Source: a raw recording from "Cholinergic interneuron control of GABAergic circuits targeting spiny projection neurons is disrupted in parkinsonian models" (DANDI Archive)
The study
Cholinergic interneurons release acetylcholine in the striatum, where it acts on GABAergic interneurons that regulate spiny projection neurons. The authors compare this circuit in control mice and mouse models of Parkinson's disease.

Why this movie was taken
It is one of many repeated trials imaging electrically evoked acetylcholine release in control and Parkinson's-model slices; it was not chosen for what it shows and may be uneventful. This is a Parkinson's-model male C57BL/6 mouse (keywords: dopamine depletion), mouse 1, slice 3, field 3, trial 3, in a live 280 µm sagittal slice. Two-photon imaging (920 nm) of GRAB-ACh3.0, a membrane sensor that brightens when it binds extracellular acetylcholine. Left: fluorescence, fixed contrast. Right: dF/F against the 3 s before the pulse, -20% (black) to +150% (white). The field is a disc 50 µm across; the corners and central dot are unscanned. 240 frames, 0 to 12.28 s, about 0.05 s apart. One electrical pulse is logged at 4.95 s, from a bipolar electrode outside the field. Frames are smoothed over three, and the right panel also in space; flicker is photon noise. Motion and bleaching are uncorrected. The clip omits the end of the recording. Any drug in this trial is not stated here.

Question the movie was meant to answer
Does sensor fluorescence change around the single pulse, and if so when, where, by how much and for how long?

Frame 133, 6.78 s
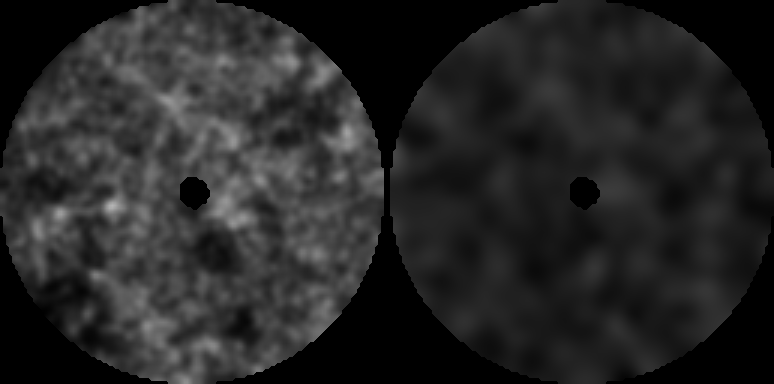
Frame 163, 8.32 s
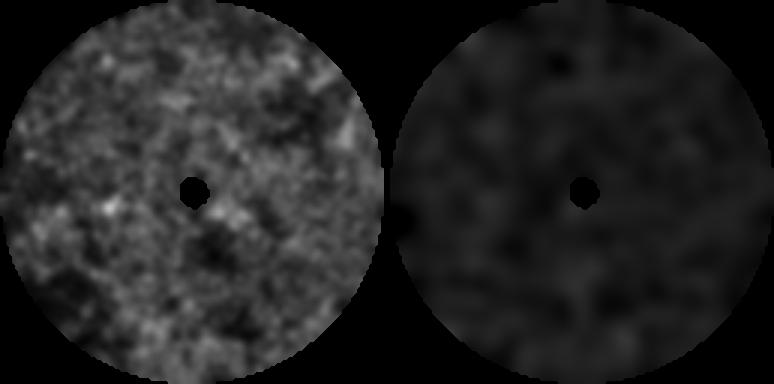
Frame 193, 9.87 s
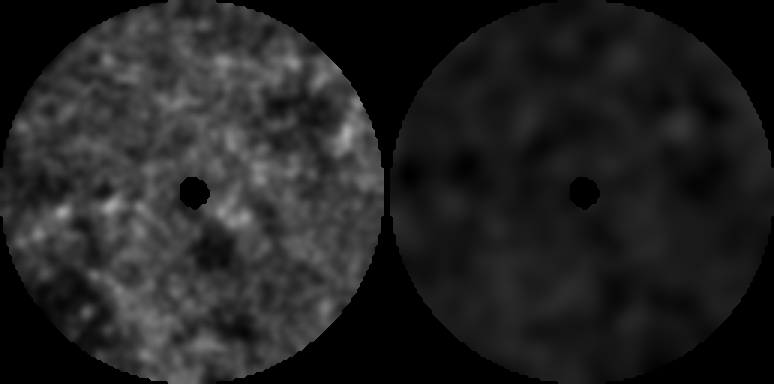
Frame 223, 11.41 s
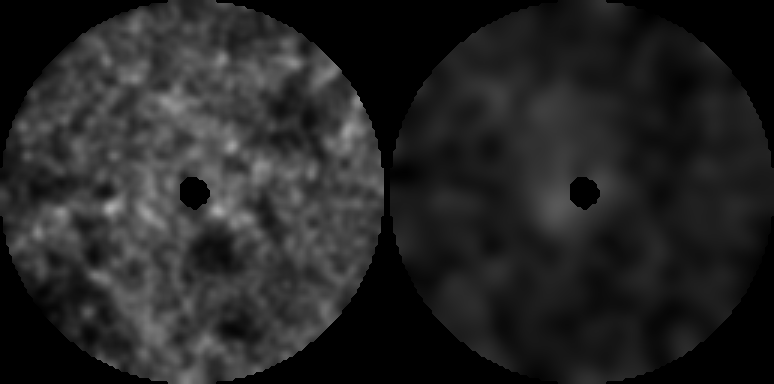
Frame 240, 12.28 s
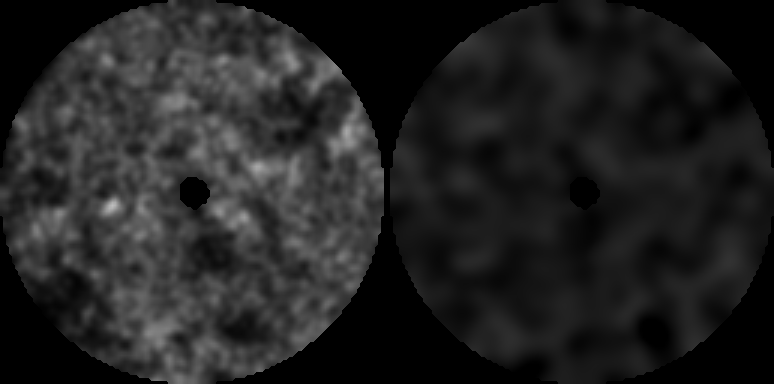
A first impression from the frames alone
Local acetylcholine transient with no logged stimulus, about 6.4 s after the pulse. Seen: a compact patch beside the centre reaches about 25-30% dF/F at 11.41 s, a fainter band above it joins, both are still present at 11.56 s, and they are gone by 11.92 s while the rest of the field stays at rest. The samples at 11.41 and 11.56 s share no raw scans through the three-frame smoothing, so independent photon noise is unlikely. The gaps and bright spots hold position, so drift is unlikely. Known: cholinergic interneurons fire spontaneously in slices, and this sensor can report release from one driven interneuron (PMC10611775). Inference: one cholinergic interneuron, or a few of its branches, released acetylcholine spontaneously, so the size and shape may approximate the footprint of one cell's arbor in dopamine-depleted striatum. Caution: the strongest signal borders the scan centre, so a scan-related artefact must be excluded.

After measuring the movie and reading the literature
One local acetylcholine-like flash without logged stimulus
In one of six brain-slice movies, about 6.5 seconds after the only logged electrical pulse, a patch about 25 µm long brightened by about 30% and faded with a time constant of about 0.2 s, as expected if acetylcholine had been released locally, although no drug test of the cause was available.

What cannot be tested comes first: this is one event in one of six movies. No antagonist, non-binding sensor, cell recording or other trial of this field was available. The brightening is seen; its chemical cause and its source are inferred.

Cholinergic interneurons fire on their own in slices (established knowledge), so an acetylcholine sensor might show release that nobody triggered. About 6.45 s after the only logged pulse, a patch beside and above the scan centre brightens by 29%, while the rest of the disc changes by less than 2%. The patch covers 9-21% of the field depending on threshold and is cut by the upper-left rim.

Two measurements favour real sensor signal. The patch fades with a time constant of 0.188 ± 0.022 s, against 0.201 ± 0.012 s for the evoked response in the same pixels. The brightening also follows the fine pattern of resting sensor fluorescence (r=0.44), beyond all 17 quiet windows. A focus change could follow structure too, and contrast around the patch rose slightly, under 2 SD, but focus would not be expected to copy the sensor's decay. There is no lateral shift.

Processing could not readily have made it. Three-frame smoothing leaks signal into neighbouring frames and softens the onset, but cannot create an event of about eight scans. Spatial smoothing blurs the edges, and the patch also appears in the less-smoothed fluorescence panel. No projection or trial averaging was used. Spiral scanning does explain why the centre lit first, as it also did after the pulse. Nothing comparable occurs at the scan centre elsewhere in six movies. The excerpt omits about 60 raw frames, so repeats may be hidden.

Several results weaken the one-cell reading. No second event exceeds 3.1 SD in this footprint, although a pacemaker cell should repeat. The edges fade over about 3-5 µm, so no arbor outline is resolved. Onset times by radius are noisy. One cell, or several neighbouring axons, remain close rivals.

None of five other movies, three Parkinson's-model and two control, shows such an event in about 41 s. An inserted copy is recovered in 5 of 5, a half-size one clearly in only 3 of 5. This supports no rate and no comparison between groups.

The source paper analyses evoked, trial-averaged responses; I found no mention of unstimulated acetylcholine events. The nearest opened paper, PMC10611775, reports spontaneous dopamine events and driven single-cell acetylcholine release in slices. What remains new is one imaged acetylcholine-sensor event with no logged stimulus: a new case of an expected kind. The other two trials of this field are the next test.

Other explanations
1. Scan or detector glitch: about 2%. For: borders the scan centre. Against: about 8 scans long, one-sided, and no other centre excursion above 4.0 SD in six movies.
2. Movement or focus shift: about 3%. For: structure-following brightening could also arise from focus, and fine contrast around the patch rose at frames 222-223 (0.244-0.245 against 0.234 ± 0.006, under 2 SD). Against: no lateral shift, surround steady, sensor-like decay.
3. Bright debris or out-of-focus light: about 3%. Against: no travelling blob; in-plane structure.
4. Photon noise: below 1% (9.9 SD).
5. Unlogged stimulus or delayed effect of the pulse: about 5%. Against: the logged pulse lit the whole disc; no late event in 5 of 5 other pulse movies. Weak recruitment of one axon, or rebound firing, is not excluded.
6. Several cholinergic cells together: about 35% overall; a form of release, not separable from one cell here.
7. Drug-induced firing: cannot be judged; treatment for this trial not stated.

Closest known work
Nearest opened: PMC10611775, acute striatal slices, two-photon. Same: driving one cholinergic interneuron reliably releases acetylcholine seen with GRAB-ACh3.0 (Supp Fig 2b, text only), and spontaneous local transmitter events occur in slices, about 1 per minute for evoked plus spontaneous. Differs: those spontaneous events are dopamine, and the acetylcholine ones are driven. Left as new: one imaged acetylcholine-sensor event without logged stimulus, with its size and decay, in a Parkinson's-model slice.
PMC5234077, Mamaligas and Ford 2016, "Spontaneous synaptic activation of muscarinic receptors by striatal cholinergic neuron firing": not openable, title seen in a reference list. By title, spontaneous cholinergic transmission is already known.
PMC8878708 (opened): model and review; spread near 1 µm from release sites on entorhinal stellate cells, so a 25-µm patch implies many sites (inference).
PMC13449880 (opened): GRAB-ACh3.0 in striatal slices, evoked signals in passages read.
PMC12711930 (abstract only): two-photon striatal acetylcholine in behaving mice.

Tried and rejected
Centre-to-rim spread: rejected. Sharp boundary, claimed in my first draft: withdrawn. Preferred evoked hot zone under the footprint: none (r 0.12 with evoked peak, -0.13 with late evoked signal). Repeats in the same footprint: none above 3.1 SD; frame 152 shows no convincing patch. Decay comparison with unmatched models (0.212 and 0.232 s) replaced by matched fits; a coarser grid fit gave 4.0-6.0 frames for both, with mixed agreement by radius. First template trace failed (NaN), redone.

